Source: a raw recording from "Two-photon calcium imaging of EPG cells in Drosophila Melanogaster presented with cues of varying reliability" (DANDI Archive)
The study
The authors image EPG neurons, the head-direction (compass) cells of the Drosophila central complex, in flies given cues of varying reliability, to ask how cue reliability shapes the head-direction signal and how cues are combined and learned.

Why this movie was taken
It is one of many recordings, not picked for what it shows. A head-fixed adult female (fly 66, 60D05/GCaMP7f) walks on an air-supported ball while a bright stripe rotates around it in open loop, independent of its turns; stripe speed, direction and position are not in the file. Two-photon imaging of the protocerebral bridge, which runs across the frame; each half maps the full circle of directions. GCaMP7f brightens with calcium. Top: fluorescence, mean of 12 planes. Bottom: rise above each pixel's 20th percentile in this clip, smoothed; leftover brain movement also shows. 138 frames, 0 to 29.88 s, about 0.22 s apart, two volumes averaged per frame; rigid in-plane motion correction, fixed contrast, no bleaching correction stated. Scale not recorded; view rotated 90 degrees, possibly mirrored. Cumulative heading in degrees at 0, 3, 6... 27 s: 0, -149, -162, -238, -231, -350, -327, -343, -388, -415.

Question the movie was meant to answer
Where along the bridge is EPG activity, and does its position or strength change while the stripe rotates and the fly turns?

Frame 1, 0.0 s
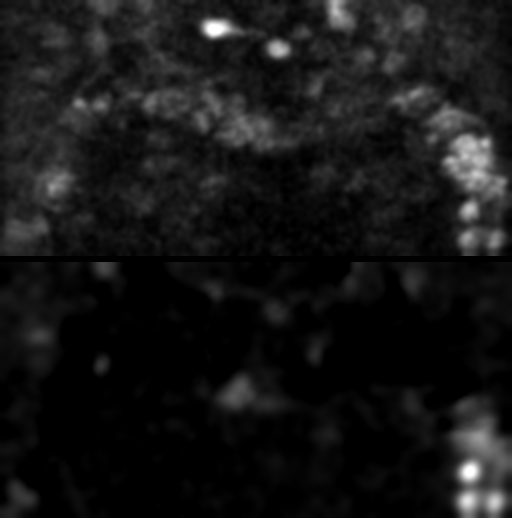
EPG neurons are the fly's compass cells. Each takes input in one wedge of the ellipsoid body and sends an axon to a glomerulus of the protocerebral bridge, the arched structure crossing the view (PMC5440168). From other work, local recurrent excitation and broad inhibition confine activity to one bump in the ring, which the bridge shows as one bump per half. Turning signals shift the bump, and ring neurons carrying visual input tie it to landmarks. Here the stripe rotates regardless of the fly's turns, so self-motion and vision can disagree. The experiment can test whether the bump moves, and whether it weakens, under that conflict.

At the start, the compass already appears to hold one direction. GCaMP7f reports high calcium in glomeruli at the lateral end of one half, with a weaker rise near the midline in the opposite half. That spacing of roughly half the bridge is expected for two copies of one heading. The glomeruli between them stay near baseline. The three evenly spaced bright spots beyond the bright lateral end are probably an acquisition artefact and not cells, since another recording of this fly begins with spots in the same place. Two bright bodies outside the arch, one with a thin process, are probably somata; they rise little, so their brightness is mostly baseline. One frame cannot show which cue set this direction.

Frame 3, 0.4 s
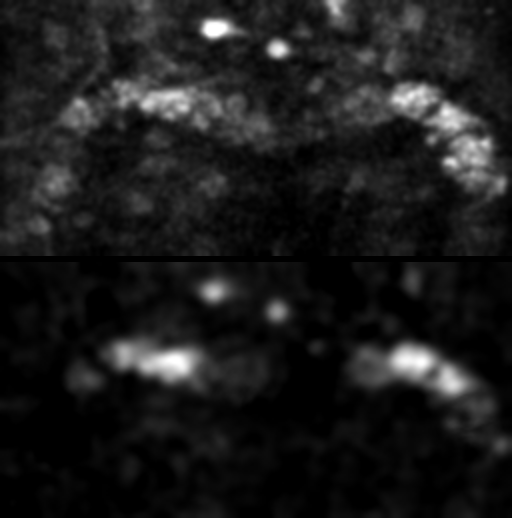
The compass has started to turn: the EPG bump moves along the bridge and strengthens within about 0.4 s. In the half where the lateral glomeruli led, the calcium rise passes to glomeruli nearer the midline. In the other half it leaves the medial glomeruli for more lateral ones. Both copies thus travel the same way across the bridge, by about two glomeruli, as one rotating heading should, supporting the two-copy reading. The lateral end left behind still glows but rises little above its own low level, so much of that glow is baseline.

In other work, PEN neurons carry turning signals from the bridge that push the bump around the ring, and fast turns raise EPG activity (PMC5440168). The fly turns 59 degrees in the first second. The bump's step is worth roughly 90 degrees or more if eight glomeruli span the circle, and it takes less than half that time. Self-motion could contribute, but unless the whole turn was compressed into this moment it looks too small, so the unrecorded stripe is a plausible pull.

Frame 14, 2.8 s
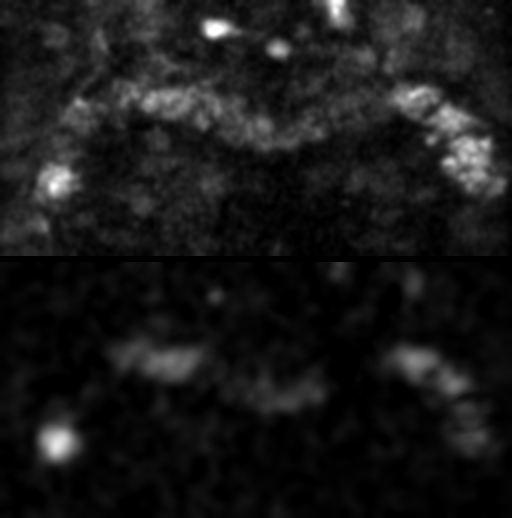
The compass first swings around one heading, then starts to lose it. Until 2.4 s, both EPG bumps move together by about two glomeruli: toward the midline in one half (called the first half from here on) and laterally in the other, then back. This paired movement fits updates of one heading. The return at 2.4 s comes while the fly makes almost no net turn, 3 degrees between 1 and 2 s, so the stripe is a plausible pull there.

By 2.8 s both bumps have dimmed, while the far lateral glomerulus of the first half becomes strongly active and a weak rise appears near the midline. The new sites lie about one bridge half apart, so they are probably two copies of a different heading, far from the old one. Old and new activity coexisting suggests a jump, perhaps as visual input recruits a new site and inhibition suppresses the old, but a fast sweep blurred by frame averaging and slow calcium decay would look similar. The lateral spot looks much brighter than its partner across the midline, yet measured against its own usual range each rises about equally, so labelling or depth probably explains the difference. The fly turns 87 degrees between 2 and 3 s, so self-motion may help drive this second move.

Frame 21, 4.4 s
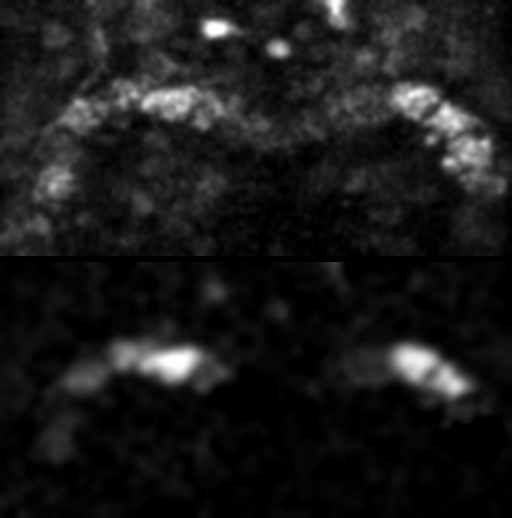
The compass leaves its old heading and then returns close to it, weak during the shift and strong once it settles. By 3.1 s the old bumps have almost gone, and EPG calcium sits at the far lateral glomerulus lit earlier, around the midline, and weakly at the opposite lateral end. Because each half maps a full circle, its two ends represent neighbouring headings, so these sites fit one heading near the map's wrap point. The lateral spot fades over several frames alongside these partners, which makes leftover brain movement less likely as its main cause.

The return looks like a sweep: activity moves laterally from the midline in one half and medially in the other, pauses near 3.5–3.9 s, then sharpens and brightens by 4.4 s. Recurrent excitation and inhibition probably rebuild the bump once inputs agree better. Whether it circled the ring or doubled back is unclear. Heading differs by only 13 degrees between 3 and 6 s, so the stripe may have contributed, but brief turns could be hidden.

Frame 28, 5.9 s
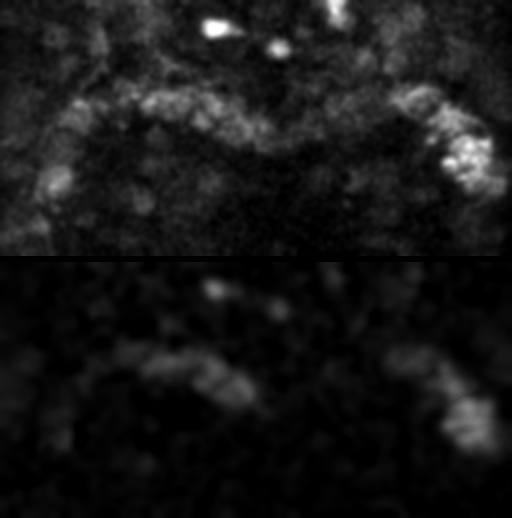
The compass settles into its strongest, sharpest state so far at about 4.6 s, then loses strength as its heading signal drifts. At the 4.6 s peak, EPG calcium is lowest at the midline and at the lateral end next to one bump, consistent with broad inhibition keeping competing headings quiet. From 4.8 s, activity spreads medially in the first half and laterally in the other, where the formerly quiet lateral glomeruli become the most active. The paired shift is about two glomeruli. It runs opposite to the backward route suggested for the preceding return; it would be a continuation only if that return had instead circled through the wrap. Old and new sites overlap throughout, so this looks like a gradual rotation rather than a jump.

Both copies broaden and dim together, with a brief partial rebound toward the old sites near 5.7 s. That wavering could reflect stripe and self-motion inputs pulling toward different headings, or weaker drive as the fly slows. Slow calcium decay may add to the width. The fly turns only about 40 degrees from 4 to 6 s, roughly one glomerulus, so turning alone probably does not account for the drift.

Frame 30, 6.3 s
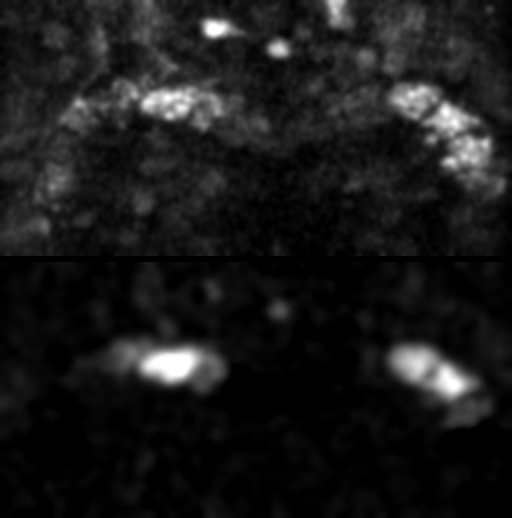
The compass reverses its drift and regains a strong, compact heading signal within about 0.4 s. In the first half, EPG calcium leaves the medial glomeruli and concentrates more laterally. In the other it leaves the lateral glomeruli for more medial ones. This paired shift of roughly one to two glomeruli brings both bumps back near their 4.6 s sites, so the earlier drift was a temporary excursion.

Position and strength change together: by 6.1 s both bumps have shifted and brightened, and by 6.3 s they are stronger and tighter, with the midline quiet. Recurrent excitation probably amplifies the favoured site while inhibition silences its flanks. The lateral glomeruli being vacated still glow, but their rise is now weak.

The fly keeps turning the same way throughout, 24 and 17 degrees in the two seconds of the drift and 44 degrees between 6 and 7 s. A turn could raise EPG activity, as in other work (PMC5440168), but turning in one direction should not make the bump reverse. The stripe passing back around the fly is the likelier pull, although its position is not known.

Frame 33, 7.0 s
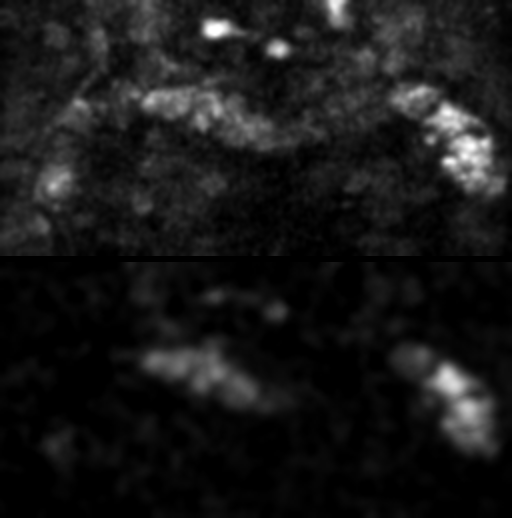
The compass holds its strong heading only briefly, then rotates away again and weakens. Until 6.5 s, EPG activity edges further in the direction of its return: one bump recruits its lateral neighbour, while its partner strengthens medially and loses its lateral flank. From 6.8 s the movement reverses. The first bump dims and stretches toward the midline, while its partner passes calcium to increasingly lateral glomeruli. This paired shift of about two glomeruli repeats the drift seen after 4.8 s.

The toward-midline copy looks dimmer, but against their own usual ranges both copies fall about equally, so they still fit one heading. A faint rise at that half's far lateral end may mark the heading nearing the map's wrap point. Slow calcium decay probably leaves some glow at vacated sites.

One steady turn would not push the bump back and then forward again. The strong state has now recurred about 2 s after its 4.6 s peak, which could reflect a periodic pull as the stripe passes; brief opposing turns are the alternative.

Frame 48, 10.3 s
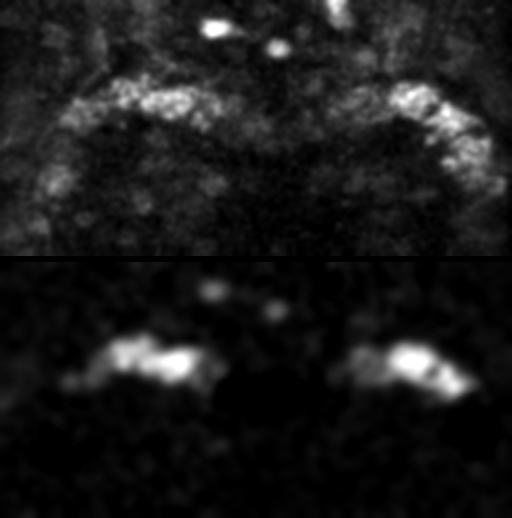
The compass reaches its map's wrap point, recovers a strong heading at about 8.5 s, drifts to the wrap again, then re-forms strongly by 10.3 s. By 8.1 s EPG calcium sits at both lateral ends and around the midline, much as at 3.1 s, supporting the earlier hint that the heading was nearing that point. At 8.3–8.5 s the bumps back out through neighbouring glomeruli, about two in all, and become bright and compact. By 8.7 s they are already returning, and until 9.8 s activity stays weak near the wrap.

At 10.0 s calcium is spread thinly along most of both halves, including the first half's lateral glomeruli and the other half's medial ones, which lie on the far side of the wrap. By 10.3 s, one copy has moved laterally and the other medially, by about three glomeruli. Both are bright, while the midline and lateral ends are quiet, so recurrent excitation and inhibition have probably re-formed one dominant heading. The far-side activity favours a fast sweep onward through the wrap or a jump over a simple retreat.

Strong states at 4.6, 6.5, 8.5 and 10.3 s are about 2 s apart, as expected if the stripe pulls the bump once per pass. Net heading changes by only 12 degrees from 9 to 10 s and 2 degrees from 10 to 11 s, making a turn an unlikely driver of the last shift.

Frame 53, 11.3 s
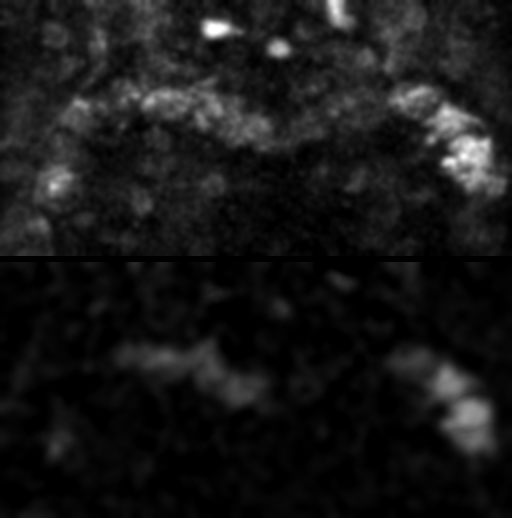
The compass drifts away from its strong heading slowly, then weakens sharply as it nears the map's wrap point. Until 11.1 s, EPG calcium edges toward the midline in one half and laterally in the other, by about one glomerulus, while both copies fade gradually. By 11.3 s both have dropped abruptly and shifted about one glomerulus further. A faint rise at the first half's far lateral end fits a heading near the wrap.

This follows the path of the drifts after 4.8 and 6.8 s, again with loss of strength. Recurrent excitation probably sustains the bump until conflicting or weaker inputs pull it apart, though a faster final sweep could also smear it. With little net turning between 9 and 12 s, the stripe is a plausible pull, but hidden turns remain possible.

The copy approaching the midline again dims more than its partner. Because this recurs at the same place, it may reflect uneven labelling or imaging depth rather than a difference in heading coding.

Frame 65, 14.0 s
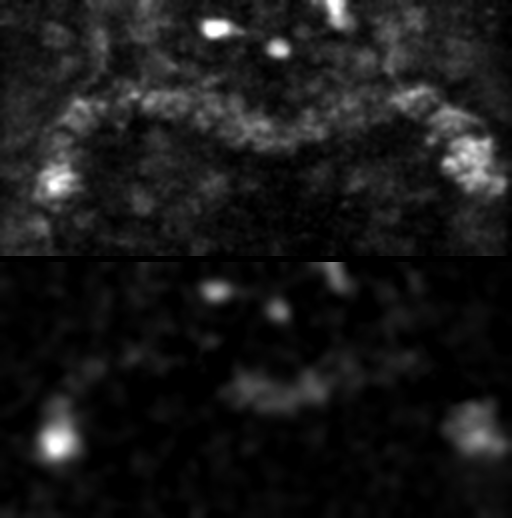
The compass briefly re-forms its heading, then moves to the map's wrap point and begins to cross it. After reaching the wrap at 11.6 s, both EPG bumps strengthen and shift back by about two glomeruli by 12.0 s, again about 2 s after the previous strong state. By 12.6 s calcium has moved to the first half's far lateral glomerulus, the midline and the opposite lateral end. It partly returns at 13.5 s, then shifts further by 14.0 s: medial glomeruli on both sides of the midline are active, and the opposite bump retreats to its outermost glomeruli. This paired pattern supports a heading rotating through the wrap, with recurrent excitation probably favouring new sites as inhibition quiets the old.

The fly turns 48 degrees from 12 to 13 s and 20 degrees from 13 to 14 s. Self-motion could contribute to this drift, but a steady turn would not explain the partial return at 13.5 s. The stripe may explain that wavering.

The far lateral glomerulus almost vanishes, then returns brightest, far outshining its midline partner. Against their own usual ranges the two rise together and about equally, so this is probably a real heading change, with the unequal brightness set by labelling or depth.

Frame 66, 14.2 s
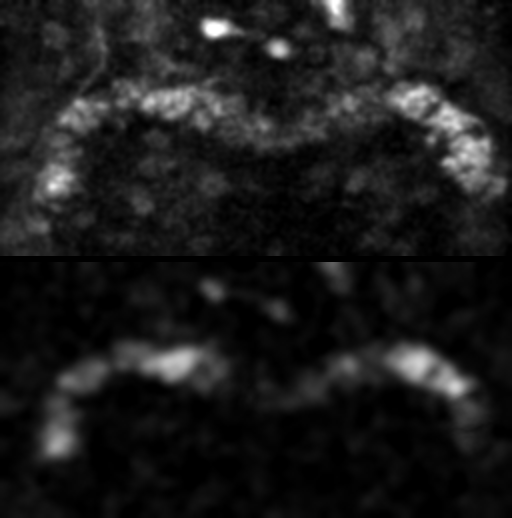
The compass leaves the wrap point, and EPG calcium spreads over new sites in both halves without yet forming a compact bump. In the first half, calcium now looks brightest near the middle, with active glomeruli linking this site back to the still-bright far lateral end. In the other half, the brightest site is mid-lateral, with a weaker rise trailing toward the midline, while the outermost glomeruli fade. Relative to their own usual ranges, the strongest glomeruli lie about two beyond the wrap, while those on the side the bump came from are also partly active. The centre of activity has moved by about three glomeruli in the same direction as before. A fast onward sweep fits, but recruitment of a second site while the old heading decays would look similar.

The step is worth roughly 135 degrees in about 0.2 s. The fly turns only 51 degrees in the whole second from 14 to 15 s, so PEN-driven turning alone is an unlikely cause. Visual input pulling the bump to the stripe's site is more plausible. Frame averaging and slow GCaMP decay probably smear the path, so inhibition may not have failed.

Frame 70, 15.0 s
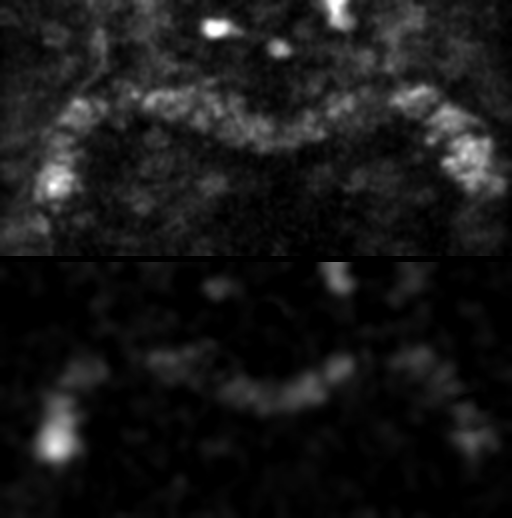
The compass strengthens beyond the wrap for less than half a second, then falls back to the map's wrap point and weakens. At 14.4 s both EPG copies are bright and the midline goes dark, but each still spans most of its half, so this heading is broader than the earlier strong states. The far lateral glomerulus fades through 14.6 s while activity two glomeruli past the wrap persists, so a new heading had been captured rather than merely smeared. By 14.8 s calcium returns to the first half's lateral glomeruli and to the other half's medial ones. By 15.0 s the far lateral glomerulus dominates, with weaker activity on both sides of the midline and at the opposite lateral end.

Intermediate glomeruli stay partly active throughout, so the bump probably reversed along its route, though two sites competing through inhibition could look similar. The crossing described at 14.2 s was therefore temporary, and one steady turn cannot explain both moves: the fly is still turning the same way, 51 degrees from 14 to 15 s, when the bump reverses. The stripe moving on could explain the reversal, as could a brief counter-turn. The lateral spot again rises in proportion with its partner across the midline, so brain movement is not needed to explain it.

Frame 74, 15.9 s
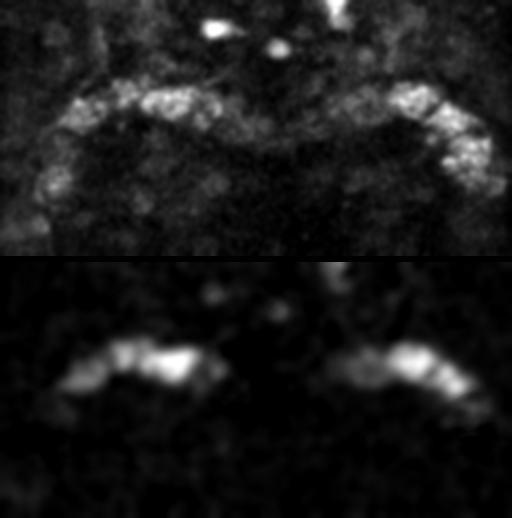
The compass lingers at the map's wrap point until about 15.5 s, then leaves it and rebuilds a strong heading within about 0.4 s. At first EPG calcium stays at the first half's far lateral end, around the midline and at the opposite lateral end, while the intermediate glomeruli fall quiet. By 15.7 s the far lateral glomerulus is fading, medial-to-middle glomeruli rise faintly in the first half, and the opposite bump reaches from its lateral end toward the midline. By 15.9 s both copies peak away from the bridge ends and are much brighter, and the midline is silent.

The 15.7 s pattern suggests the bump continued in the direction of its 14.8 s reversal. At 15.9 s, however, the glomeruli that this route would reach last are at least as active as those it would reach first, so the final three-glomerulus step may be a jump, or a fast pass the other way through the wrap. Recurrent excitation and inhibition probably amplified the new site abruptly once inputs agreed. The fly turns back by 26 degrees between 15 and 16 s, much less than the bump's shift, so the stripe is the more plausible pull.

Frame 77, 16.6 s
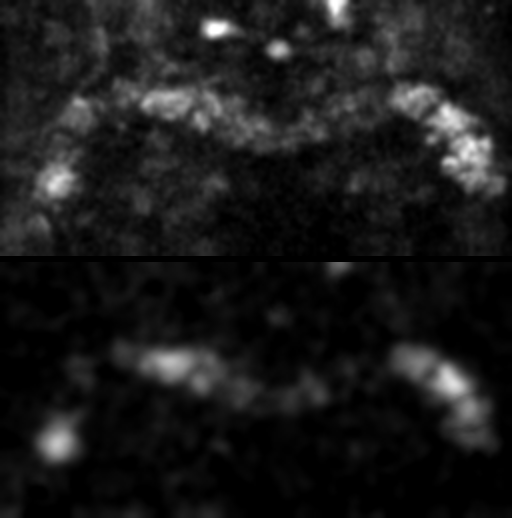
The compass strengthens its new heading until 16.1 s, then turns back toward the map's wrap point and weakens. At the 16.1 s peak, both EPG bumps are brighter at unchanged sites, with the midline quiet, so recurrent excitation and inhibition were probably still consolidating that heading. By 16.4 s, the first half's bump loses its lateral flank and gains medially, while its partner loses its medial flank and gains laterally. By 16.6 s both have dimmed, calcium reaches faintly to the midline, and the first half's far lateral glomerulus has become strongly active.

That glomerulus rises together with its weaker-looking partner across the midline, and equally against their own usual ranges, so brain movement is an unlikely cause. The main bump is still about two glomeruli short of the wrap, so these two could be the leading edge of a heading approaching it, or copies of a second, competing heading just beyond it.

The route repeats the drifts after 4.8, 6.8 and 10.3 s, again with loss of strength, and the strong state came about 2 s after the one at 14.4 s. Net turning is only 3 degrees from 16 to 17 s, so the stripe may be pulling the bump, though brief turns remain possible.

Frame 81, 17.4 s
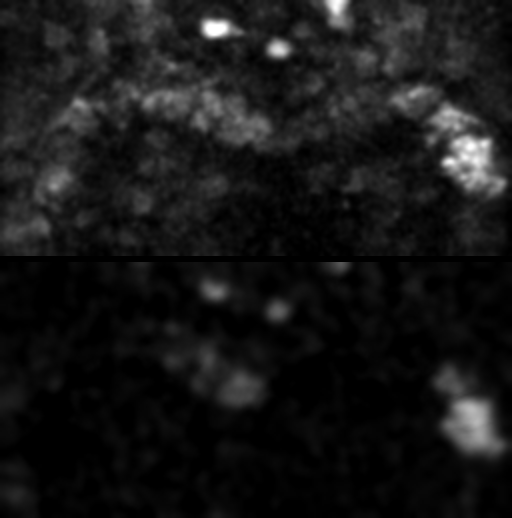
The compass moves slowly toward its map's wrap point, while a second site that had lit beyond that point is silenced. In the first half, EPG calcium drops out of the middle glomeruli and weakens until only the one or two near the midline stay faintly active. Its partner gives up its medial flank and gathers at the opposite lateral end, still fairly bright. The peak holds the same glomeruli until about 17.2 s and then shifts by about one glomerulus, so most of the change is trimming of the vacated flank.

The far lateral glomerulus fades by 17.0 s, together with the weak rise across the midline. The main bump moves closer to the wrap as they fade, so they probably marked two copies of one briefly competing heading, now suppressed by inhibition.

The medial copy again looks dimmer, supporting uneven labelling or imaging depth. Slow calcium decay may make the loss of the old flank look more gradual than it was. Net turning of a few degrees leaves the stripe a plausible pull.

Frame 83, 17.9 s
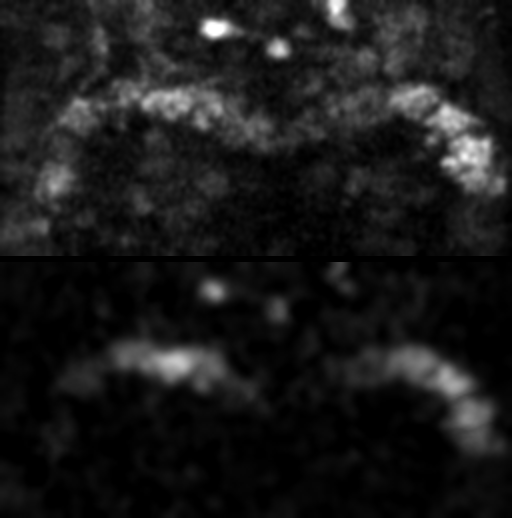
The compass holds weakly near its map's wrap point until 17.7 s, then recruits a heading away from it within a single frame, about 0.2 s. In the first half, EPG calcium builds strongly around the middle glomeruli. The opposite bump spreads medially. The old sites near the wrap stay active, so each copy now covers about six glomeruli, and its centre has moved by only one to two, back toward the earlier heading.

The new glomeruli light together instead of one after another, while the old ones persist. This suggests that input has recruited a second site before inhibition has silenced the first. A quick sweep smeared by frame averaging and slow GCaMP decay would look similar.

The recovery comes about 2 s after the 16.1 s peak, in step with the earlier strong states, so a periodic pull from the stripe is plausible. Net heading changes by only a few degrees from 17 to 18 s, so a sustained turn is an unlikely driver. The first half's copy looks brighter as it leaves the midline, again fitting uneven labelling or imaging depth.

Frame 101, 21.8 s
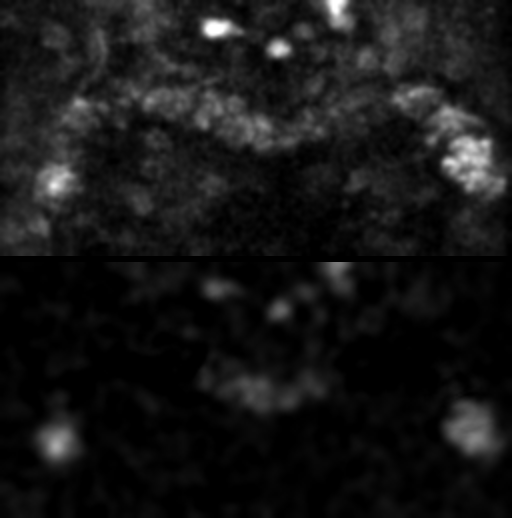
The compass splits between two headings, rebuilds one strongly, then moves back to its map's wrap point. At 18.5 s EPG calcium is spread almost evenly over both halves. From 18.8 to 19.6 s two sites stand out in each half, roughly half the map apart: one near the wrap, brightest at the opposite lateral end, and one about two glomeruli beyond the midline side of the wrap, seen as a separate spot in the other half and more faintly in the first. Both sites keep matching copies, so two headings are probably competing, with neither strong enough for inhibition to silence the other. By 19.8 s both copies are bright between these sites and the midline is silent, as expected once recurrent excitation restores one bump.

The bumps then move together, medially in the first half and laterally in the other, while dimming. Most of this shift, about three glomeruli, takes only 0.6 s and is over by 20.7 s. The heading then holds near the wrap until 21.6 s, and by 21.8 s activity sits at both lateral ends and on both sides of the midline, with the glomeruli between them quiet.

The strong state again follows the last recovery by about 2 s. Heading changes by only about 20 degrees net from 18 to 21 s, so the stripe plausibly pulls, though brief turns could be hidden.

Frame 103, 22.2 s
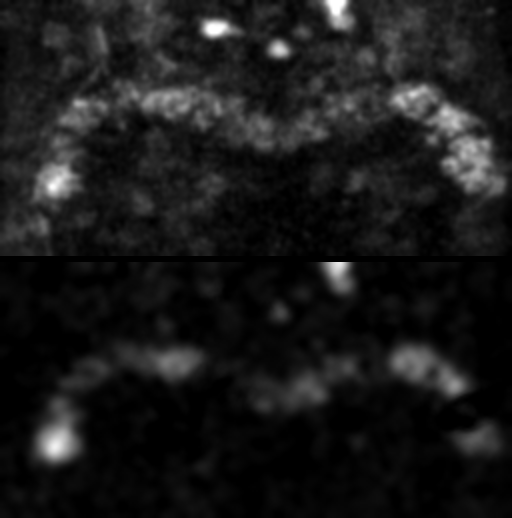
The compass continues into its map's wrap point, then becomes broad and weakly divided. By 22.0 s, the first half's far lateral glomerulus strengthens and begins to recruit its medial neighbour. The midline rise shifts into the other half, whose lateral bump shrinks to the outermost glomeruli.

By 22.2 s, EPG calcium reaches the middle of the first half through a weak chain of active glomeruli from its bright lateral end. The opposite copy reappears mid-laterally, with a weaker trail toward the midline. This resembles the 14.2 s frame, but here the sites at the wrap remain the strongest and the middle glomeruli reach only about half of their usual range. The heading has therefore not clearly left the wrap; a second site is being recruited while inhibition has not yet chosen.

The fly turns 45 degrees between 21 and 22 s, about one glomerulus, which matches the step onto the wrap by 22.0 s and could drive it through PEN input. Net turning after 22 s is small. The middle glomeruli light about 2.4 s after the 19.8 s state, so the stripe is the more plausible source of that second activation.

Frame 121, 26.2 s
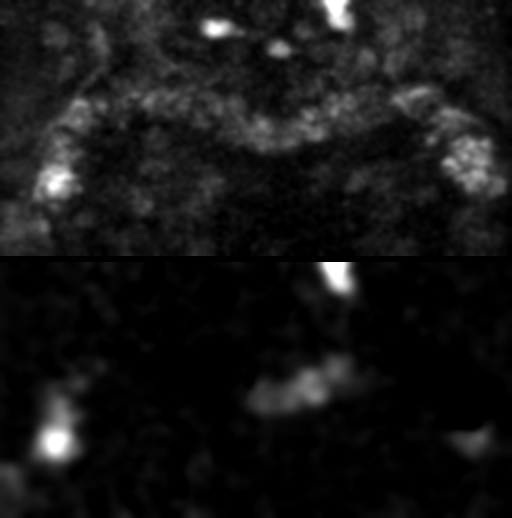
The compass moves back and forth across its map's wrap point, then settles there. By 22.9 s EPG calcium has left the middle of the first half for its lateral end, the midline and the opposite lateral end, so the activation of the middle glomeruli at 22.2 s was temporary. At 23.6 s the heading lies slightly on the near side, with faint medial glomeruli in the first half and a stronger opposite lateral end. By 24.2 s both copies are bright and broad about two glomeruli beyond the wrap, but by 24.9 s they have fallen back.

From 24.9 to 26.2 s the pattern barely changes and the intermediate glomeruli stay quiet, so inhibition is probably holding a single heading at the wrap. Against their own usual ranges these glomeruli are about as active as those of the earlier strong headings, so this is a firmly held state. The recovery near the middle of the bridge that had come about every 2 s fails to appear near 26 s. The very bright far lateral spot rises equally with its partner across the midline. A soma brightens gradually while two others fade, which suggests slow brain drift and cannot explain that matched rise.

Heading changes by 7 to 13 degrees each second from 23 to 26 s, always in the same direction. Such slow turning cannot explain the swing out and back, whereas the stripe or brief counter-turns could.

